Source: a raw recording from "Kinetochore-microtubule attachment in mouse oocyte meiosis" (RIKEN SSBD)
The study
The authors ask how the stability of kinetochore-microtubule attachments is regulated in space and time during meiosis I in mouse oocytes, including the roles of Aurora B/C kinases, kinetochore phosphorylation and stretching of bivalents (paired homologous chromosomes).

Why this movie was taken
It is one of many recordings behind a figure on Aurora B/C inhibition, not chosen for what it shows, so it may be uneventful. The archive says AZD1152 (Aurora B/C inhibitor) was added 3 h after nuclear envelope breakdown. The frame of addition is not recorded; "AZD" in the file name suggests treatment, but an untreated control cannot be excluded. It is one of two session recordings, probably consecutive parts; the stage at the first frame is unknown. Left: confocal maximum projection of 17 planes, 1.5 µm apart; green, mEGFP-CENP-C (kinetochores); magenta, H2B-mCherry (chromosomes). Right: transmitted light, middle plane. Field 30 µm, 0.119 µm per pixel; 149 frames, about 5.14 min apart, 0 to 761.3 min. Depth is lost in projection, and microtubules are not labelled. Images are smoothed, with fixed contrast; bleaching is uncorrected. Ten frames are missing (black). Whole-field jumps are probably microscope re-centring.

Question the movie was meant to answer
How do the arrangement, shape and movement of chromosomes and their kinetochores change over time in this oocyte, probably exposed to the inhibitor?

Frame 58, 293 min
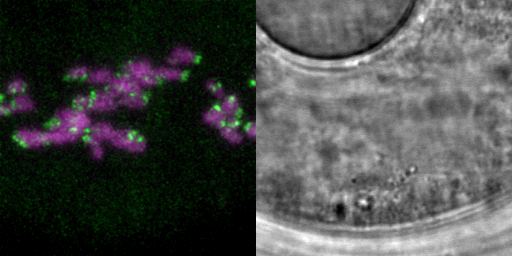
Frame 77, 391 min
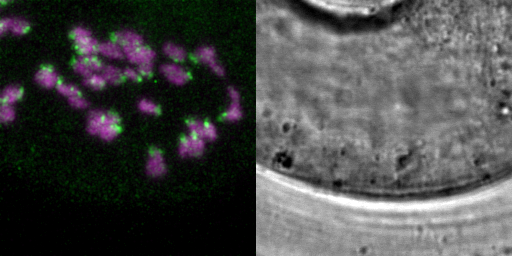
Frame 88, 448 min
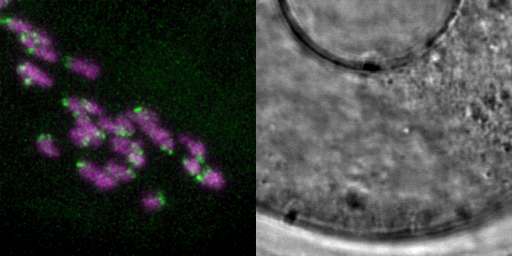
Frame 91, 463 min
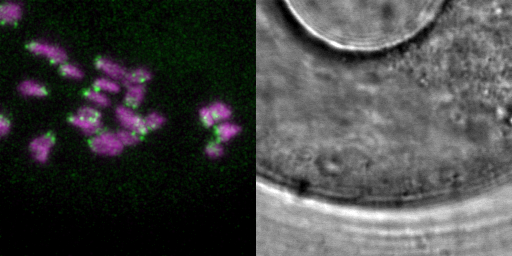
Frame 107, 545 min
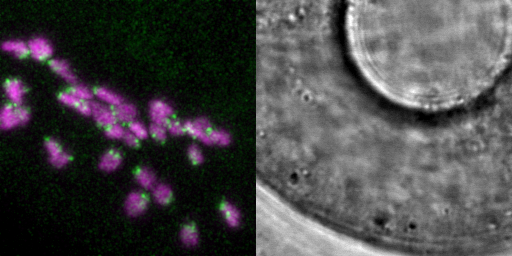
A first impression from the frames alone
Chromosomes keep switching partners and direction for hours, which is odd if Aurora B/C inhibition made attachments hyper-stable. Clusters, files and gaps form and dissolve within one to a few frames throughout 293–761 min, and neighbours carry CENP-C facing opposite ways. With error correction lost, one might expect paired sister kinetochores to be pulled to one pole and remain there, giving two stable groups. Continued exchange suggests either that attachments still turn over, that movement is motor-driven and lateral rather than end-on, that poles themselves split and move, or that the drug is absent or incomplete.

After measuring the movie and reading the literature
Chromosomes never settle after a failed egg division
In one mouse egg that failed to pinch off its first polar body, the projected chromosome pattern kept changing for about eight hours and never settled, but whether single chromosomes switched partners, direction or pole could not be tested.

What the data cannot show comes first. Switching of partners, direction or pole by single chromosomes is untested: frames are five minutes apart and projected. A rigid array rolling by about 45-60 deg per frame would give the same correlation as observed, and neither spot matching nor axial profiles could exclude it.

What is seen is one oocyte that attempted anaphase I, with two groups still joined by chromatin, and withdrew its polar-body-like bulge. The chromosomes collapsed into one mass and then spread along a band. From frame 58 to the end, after in-plane alignment, correlation between successive H2B images is 0.57 and reaches a floor of about 0.42 within 20 min. All 77 usable pairs fall below the least stable pair of the L10 plate, and 75 of 77 below that of L4 meiosis I. No later window settles. L10, by contrast, settles from 0.70-0.82 to about 0.9 within a few frames.

Two facts temper this. The array overflows the field, and magnified controls lose correlation too. With that allowed for, the late array matches AZD_1_L1 prometaphase I at lag 4. What is unusual is the duration, not clearly the speed. Small rolls (20 deg or less) predict 0.74 or more, above the observed maximum of 0.71, so rolling alone would have to be large and repeated for hours. CENP-C facing is mixed: 60% outward against 51% shuffled, and neighbours agree in 57% of pairs.

The paradox is weak. Loss of Aurora B/C blocks correction but need not stop movement. In PMC3937256, the nearest paper opened, AURKC-LA chromosomes oscillated throughout imaging while carrying abnormal attachments, and a mutant perturbing both kinases retracted polar bodies in a way likened to AZD1152. AZD1152 also misaligns chromosomes at metaphase II. Normal prometaphase II is mobile too but resolves in about 70 min.

I favour an inhibited oocyte that failed cytokinesis and entered a second M phase with an unreduced set. Inhibition, spindle shape, attachments and cause are inferred. Rolling, absent or partial drug, lateral motor-driven movement, and effects of cytokinesis failure itself remain open. The siblings divided, but their treatment is unknown and none failed division, so neither repetition nor drug dependence could be tested.

The source abstract does not cover this phase, and the full paper was unavailable. What remains new is the long unsettled pattern after retraction in one oocyte: a new case of a known kind. A treatment record, fast 3D tracking and labelled microtubules would decide.

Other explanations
1. 3D rolling, bending or spindle-axis change, each chromosome keeping its pole (about 0.35 as main contributor). FOR: a rigid roll of about 45-60 deg per frame reproduces 0.57; axial and spot tests lack power. AGAINST: rolls of 20 deg or less predict 0.74 or more, above all 77 observed pairs (maximum 0.71), so large rolls would be needed in nearly every interval for hours; clusters also appear to split and merge between frames, a visual impression that rolling may mimic.

2. Attachments turn over because inhibition is absent, late or partial (about 0.25). FOR: exposure unrecorded. AGAINST: retraction resembles published inhibition, which is not proof.

3. Lateral, motor-driven movement with few end-on attachments (about 0.3, compatible with the best explanation). FOR: mixed facing, weak outward bias. Not testable here.

4. Consequence of unreduced, linked chromosomes (threads in frames 73-78), an abnormal spindle after failed cytokinesis, or phototoxicity (about 0.25). Needs an untreated oocyte with failed cytokinesis; none available.

5. Cropping or other imaging artefact as the sole cause (about 0.05). Cropping lowers scores substantially, but cropped controls stay at 0.69-0.87 at lag 1; no duplicate frames.

The rivals overlap, so these figures do not sum to 1.

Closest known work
NEAREST: PMC3937256 (passages opened). Same: mouse oocytes with perturbed AURKB/C; polar body extruded then retracted, likened to AZD1152; AURKC-LA chromosomes oscillate between nearly aligned and misaligned for the whole movie; abnormal merotelic and syntelic attachments. Differs: the oscillation is in meiosis I in AURKC-LA, 20-min frames. What is left as new is only the hours-long unsettled pattern after retraction, in one oocyte.

PMC11442388 (opened). Same: EGFP-CENP-C, H2B-mCherry, AZD1152 or GSK1070916, live metaphase II misalignment; single chromatids oscillate. Differs: drug added at metaphase II, 2 h followed.

PMC6680117 (passages opened). Same: scattered, mobile chromosomes with syntelic and merotelic/lateral attachments in normal prometaphase II. Differs: resolves in 70 +/- 20 min.

PMC4534787 review (passages opened): Aurora-C kinase-dead gives misalignment, attachment errors, cytokinesis failure and polyploid oocytes, partly recapitulated by high-dose ZM447439 and AZD1152.

PMC7363986 (passages opened): source result second-hand. PMC12214816 (passages opened): AZD1152 used as an Aurora B/C control; no match in the passages read.

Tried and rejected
Rigid spot matching: low power, meiosis I controls give 0.57-0.60 at lag 1 and about 0.48 at long lags. Axial profiles to exclude rolling: no discrimination in meiosis I. Simulated rigid roll: shows large rolls can mimic the result; the simulated array is idealised (40 Gaussian blobs), and its independent floor (0.49) differs from the measured floor (0.42), so its angles are approximate. Isolated-component facing: only 104 regions, clumps likely; 75% alike (n=28) became 57% (n=444). Outward facing falls to 34% beyond 12 um, not interpreted because cropping biases the centre. Per-chromosome tracking was not attempted: about 1.2 isolated components per frame.

